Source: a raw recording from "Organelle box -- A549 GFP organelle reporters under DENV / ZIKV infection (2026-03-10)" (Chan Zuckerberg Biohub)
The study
Live A549 human lung adenocarcinoma cells, each well carrying one GFP-tagged organelle marker (NPM1, H2BC21, ACTB, SLC3A2 or G3BP1), were imaged in 3D every 6 h on a spinning-disk confocal in two uninfected wells, a dengue-virus well and a Zika-virus well.

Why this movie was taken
It is one of 16 dengue fields (well C5) with the G3BP1 marker, part of a collection for comparing organelle reporters with and without infection; it was not chosen for what it shows. Left: GFP-tagged G3BP1, a marker for stress granules, as a maximum projection that may not span the cells' whole depth (gamma 0.7, fixed contrast; the brightest parts can saturate). Right: label-free phase of the same field, one plane. No channel reports which cells are infected. Four frames, at 0, 6, 12 and 18 h after the first; filming began a few hours after virus was added, dose not given. 0.353 µm per pixel. Cells can move, divide or detach unseen between frames; bleaching, drift and focus are uncorrected. Fields of one well may overlap and are not independent replicates.

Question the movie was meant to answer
Do the distribution and brightness of GFP-G3BP1, and the cells' appearance in phase, change over 18 h in a dengue-exposed well, and how does this compare with uninfected and Zika wells?

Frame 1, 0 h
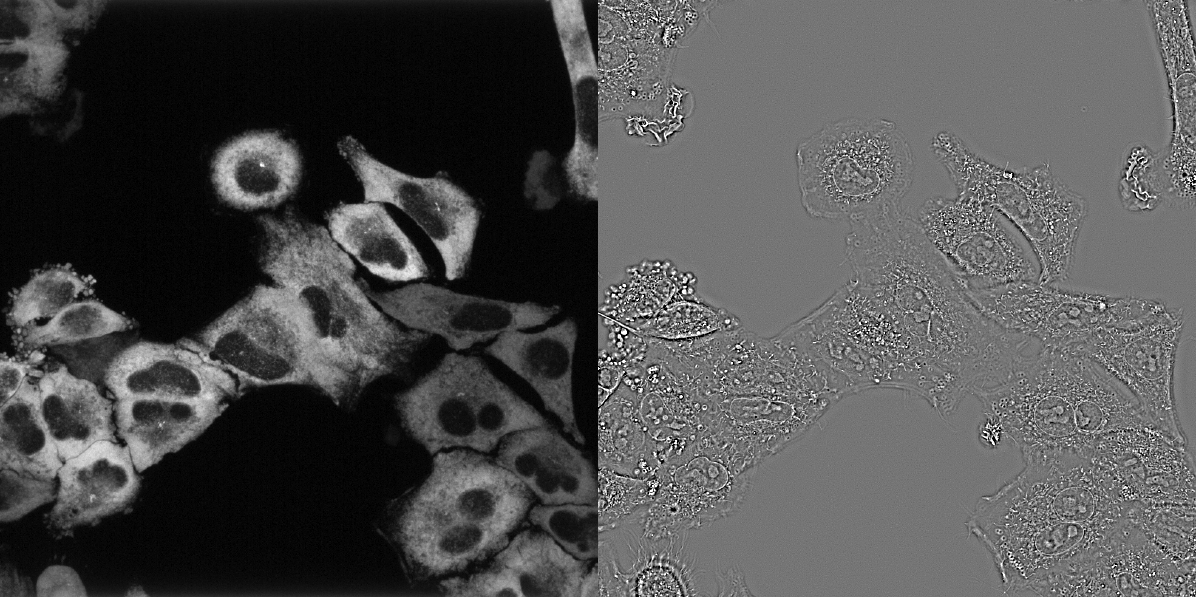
G3BP1 is sitting where it belongs in unstressed cells: dispersed through the cytoplasm of these A549 cells and largely kept out of their dark, sometimes paired or lobed nuclei. G3BP1 is an RNA-binding protein. In other work, when stress kinases such as PKR halt translation initiation, untranslated mRNA spills off ribosomes and G3BP1 condenses with it into stress granules, which dissolve once translation resumes. Dengue replicates its RNA on remodelled ER membranes and could trigger this response, yet dengue and Zika are known to blunt it [PMC5225315], and dengue's noncoding subgenomic RNA can bind G3BP1 directly [PMC4081823]. The experiment therefore asks whether the pool condenses, changes in amount or stays dispersed.

At this point, a few hours after virus was added, no cell shows the many scattered cytoplasmic granules of a full stress response. A few cells, including a disc-shaped one, hold one or several small bright spots beside or over the nucleus; uninfected A549 cells filmed the same way carry similar spots, so these are probably a baseline accumulation rather than a response to virus. Neighbours differ in brightness, probably through unequal reporter expression or thickness. Most cells are spread in islands with intact nuclei and nucleoli in phase. A cluster of compact cells at the left edge is blebbing, which injured cells do but so do cells re-spreading after division; one frame cannot tell these apart.

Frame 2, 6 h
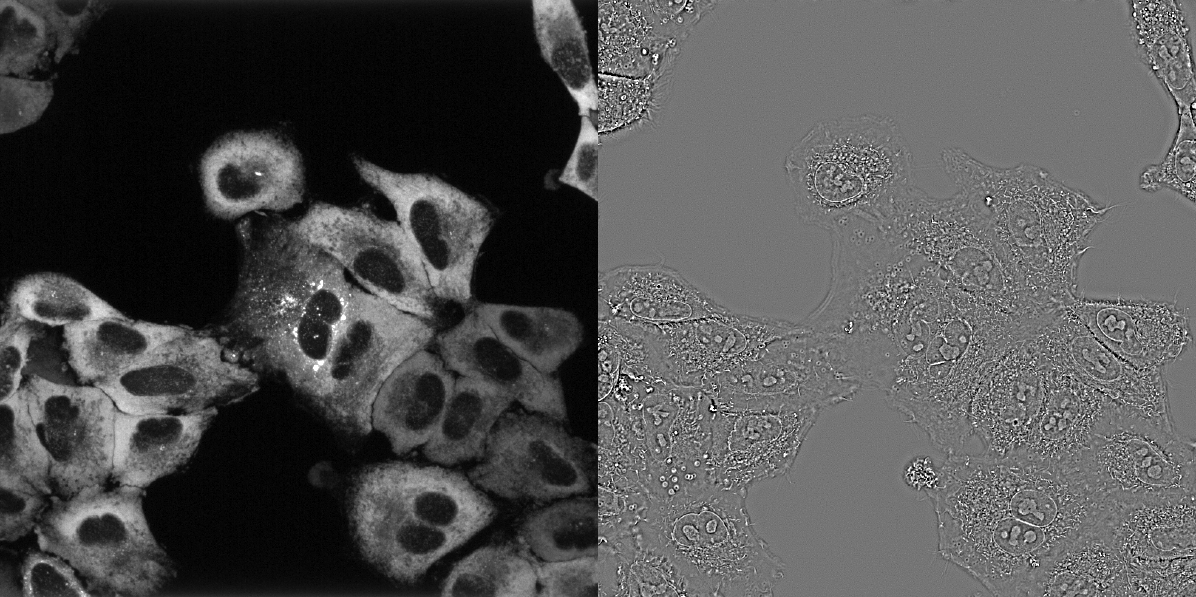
In one cell near the centre, G3BP1 has condensed: bright granules of mixed size crowd its two-lobed or paired nuclei and scatter into the cytoplasm, where the dispersed signal is dimmer than in neighbours. That fits recruitment from the soluble pool into stress granules, probably after a block in translation initiation, although the thin cytoplasm there also lowers the signal. Spots over the nuclei may lie above or below them in the projection. The cell remains spread in phase, so condensation has not come with visible death.

Touching neighbours keep G3BP1 dispersed, pointing to a trigger within this cell rather than well-wide stress. Viral RNA sensed by PKR is one candidate. No cell in three uninfected fields at this time shows such a burst, whereas a few cells in another dengue field and in a Zika field do, which favours a virus-linked cause over spontaneous stress; infection is still unmarked in this cell. Granules can form within minutes, so onset is unresolved.

The disc-shaped cell retains its single juxtanuclear spot, unchanged while the other cell condensed its pool, which fits a separate, stable accumulation. The left-edge cells are now spread with little blebbing, so the blebbing was probably transient re-spreading, unless those cells left.

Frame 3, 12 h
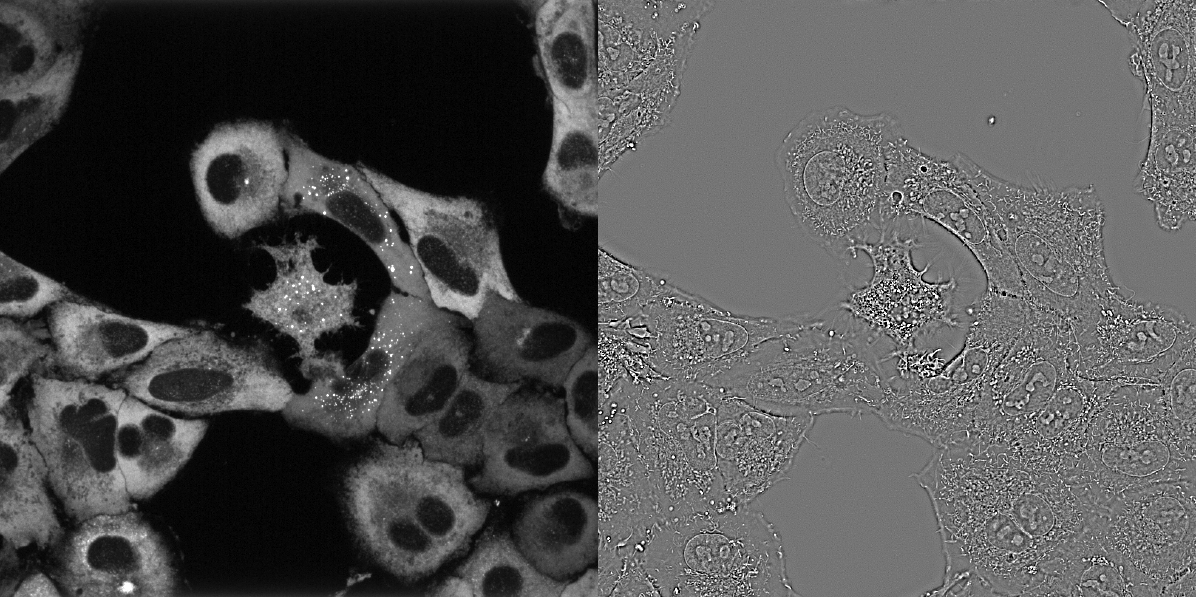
G3BP1 condensation now involves two more cells, both bordering the one that responded first. Their cytoplasm is speckled with many small, discrete granules amid plenty of dispersed G3BP1, so only part of the visible pool has been recruited; how far translation is blocked cannot be read from that fraction. They remain spread with visible nuclei. A separate cell at the lower edge holds one large bright body, about 3.5 µm across, instead of scattered granules, so it may be a different kind of accumulation.

Between the two responders, the cell that is most likely the earlier responder has shrunk away from its neighbours into a spiky, dense body, leaving gaps on either side. Its place fits, but its paired nuclei can no longer be followed. It still carries granules, but its nucleus does not stand out, probably because thickened cytoplasm covers it or its nuclear envelope has failed. It is probably dying, though nothing shows that the granules caused this.

The clustering weakens the idea of a purely cell-private trigger. Early viral spread, shared initial infection or stress from the collapsing neighbour could each explain it. Most other cells keep G3BP1 dispersed, as do all cells in three uninfected fields at this time, which argues against stress common to the whole culture. The disc-shaped cell keeps its single spot.

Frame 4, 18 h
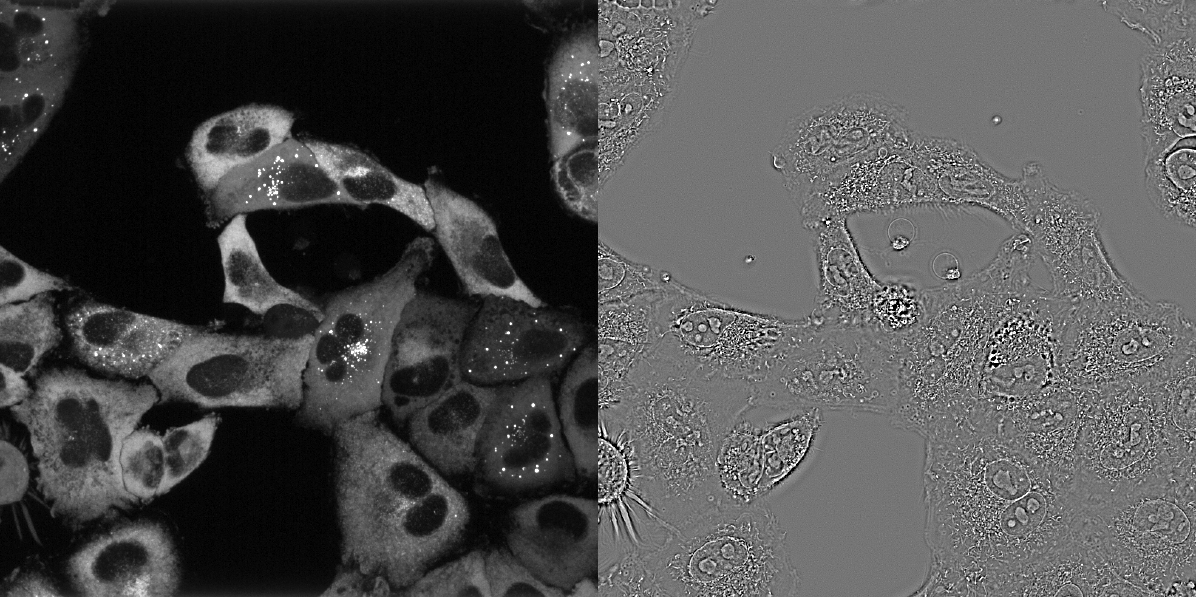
G3BP1 condensation is now breaking out in separate parts of the field: about four more areas contain granule-bearing cells, including both upper corners, two cells on the right side of the main island and a cell to the left. Because several do not border the collapsed cell, stress from that dying neighbour cannot be the whole explanation. Staggered onset fits asynchronous infection. In other A549 cultures, dengue virus 4 raises PKR-dependent eIF2α phosphorylation after 12 h, peaking at 24 h [PMC10653888], so late condensation through PKR is plausible. Three uninfected fields still show none at this time, making stress from culture or imaging alone unlikely.

The two 12 h responders probably persist, still spread, with granules now gathered beside their nuclei. Stress granules elsewhere start small and diffuse and coalesce near the nucleus along microtubules [PMC3216988], though they could also have dissolved and re-formed here.

Where the collapsed cell lay, phase shows a compact granular body and debris, with only a dim G3BP1 residue, roughly a fifth of the collapsed cell's signal. It probably died and leaked its contents. A narrow granule-free cell now sits beside the remnant; it is probably an immigrant or a daughter cell, but recovery is not strictly excluded. The later responders show that granule-bearing cells need not die within 6 h.

The disc-shaped cell's place is taken by a cell with a lobed or paired nucleus and only faint spots, so it may have divided or been replaced. A rounded cell with retraction fibres at the left edge is probably in mitosis, so cells outside the granule-bearing group still divide.

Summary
G3BP1 is an RNA-binding protein that normally disperses through the cytoplasm. In other work, when translation initiation stalls, it condenses with untranslated mRNA into stress granules. At 0 h these A549 cells kept G3BP1 mostly dispersed, with only isolated spots like those of uninfected cells. By 6 h one central cell had condensed it into granules of mixed size around its nuclei, while touching neighbours had not. By 12 h two adjacent cells carried many small granules, and the probable first responder had collapsed into a spiky, granule-bearing body. By 18 h only a dim G3BP1 residue and compact debris lay there, so it probably died. The two later responders probably remained spread, with granules gathered beside their nuclei, while about five new responders appeared elsewhere, including in separate islands. Many cells still kept G3BP1 dispersed, and at least one was probably dividing. The cells thus responded asynchronously, as unequal infection, local stress or both could cause. Identities across the 6 h gaps are inferred, and granules may have formed and dissolved unseen.

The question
G3BP1 distribution clearly changed: one cell showed scattered granules at 6 h, three at 12 h and about seven at 18 h. In phase, most cells stayed spread with visible nuclei; the main change was one cell's collapse at 12 h and debris at 18 h.

Three uninfected fields from two wells showed no cell with a burst of scattered granules at any time, only isolated spots or a few specks near the nucleus. A second dengue field went from none to about two, three and eight granule-bearing cells, and one Zika field from none to about three, five and four. Granules therefore go with virus-exposed wells, and are not specific to dengue. With one well per virus, and infection unmarked, this is an association, not proof that a responding cell was infected. It is notable because other work found no stress granules in dengue-infected Huh7 cells [PMC5225315], whereas in A549 cells dengue 4 and Zika both raise PKR-dependent eIF2α phosphorylation by 24 h [PMC10653888].

Mean brightness per cell area fell by about 20% over 18 h here, about 20% in the other dengue and Zika fields, and 8 to 20% in uninfected fields. Bleaching, spreading or expression could explain most of this, so no virus-specific change in G3BP1 amount is shown.

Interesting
1. Granules in the two 12 h responders went from scattered to clustered beside the nucleus by 18 h. This could mean fusion and microtubule transport, as seen for arsenite granules in HeLa cells [PMC3216988], or dissolution and re-formation. I am moderately sure of the change, less of cell identity. Imaging every few minutes, with and without nocodazole, would separate these.

2. Several granule-bearing cells at 18 h have dimmer dispersed G3BP1 than granule-free neighbours. Recruitment, reduced reporter synthesis or low prior expression could explain it; the two on the right were already dim before they had granules, so confidence is low. Integrate whole-cell 3D signal over time, label new protein with puromycin, and stain for viral RNA, phospho-PKR and phospho-eIF2α.

3. At 18 h one granule-free cell in the main island shows conspicuous dark bodies around its nucleus in phase, with small voids in its G3BP1 signal around the nucleus. They could be vacuoles, lipid droplets or remodelled membranes; I am fairly sure they are there but not what they are. Cells in an uninfected field show a few similar bodies, so they need not reflect infection. Lipid-droplet, lysosome and dengue NS3 staining, compared with uninfected wells, would tell.

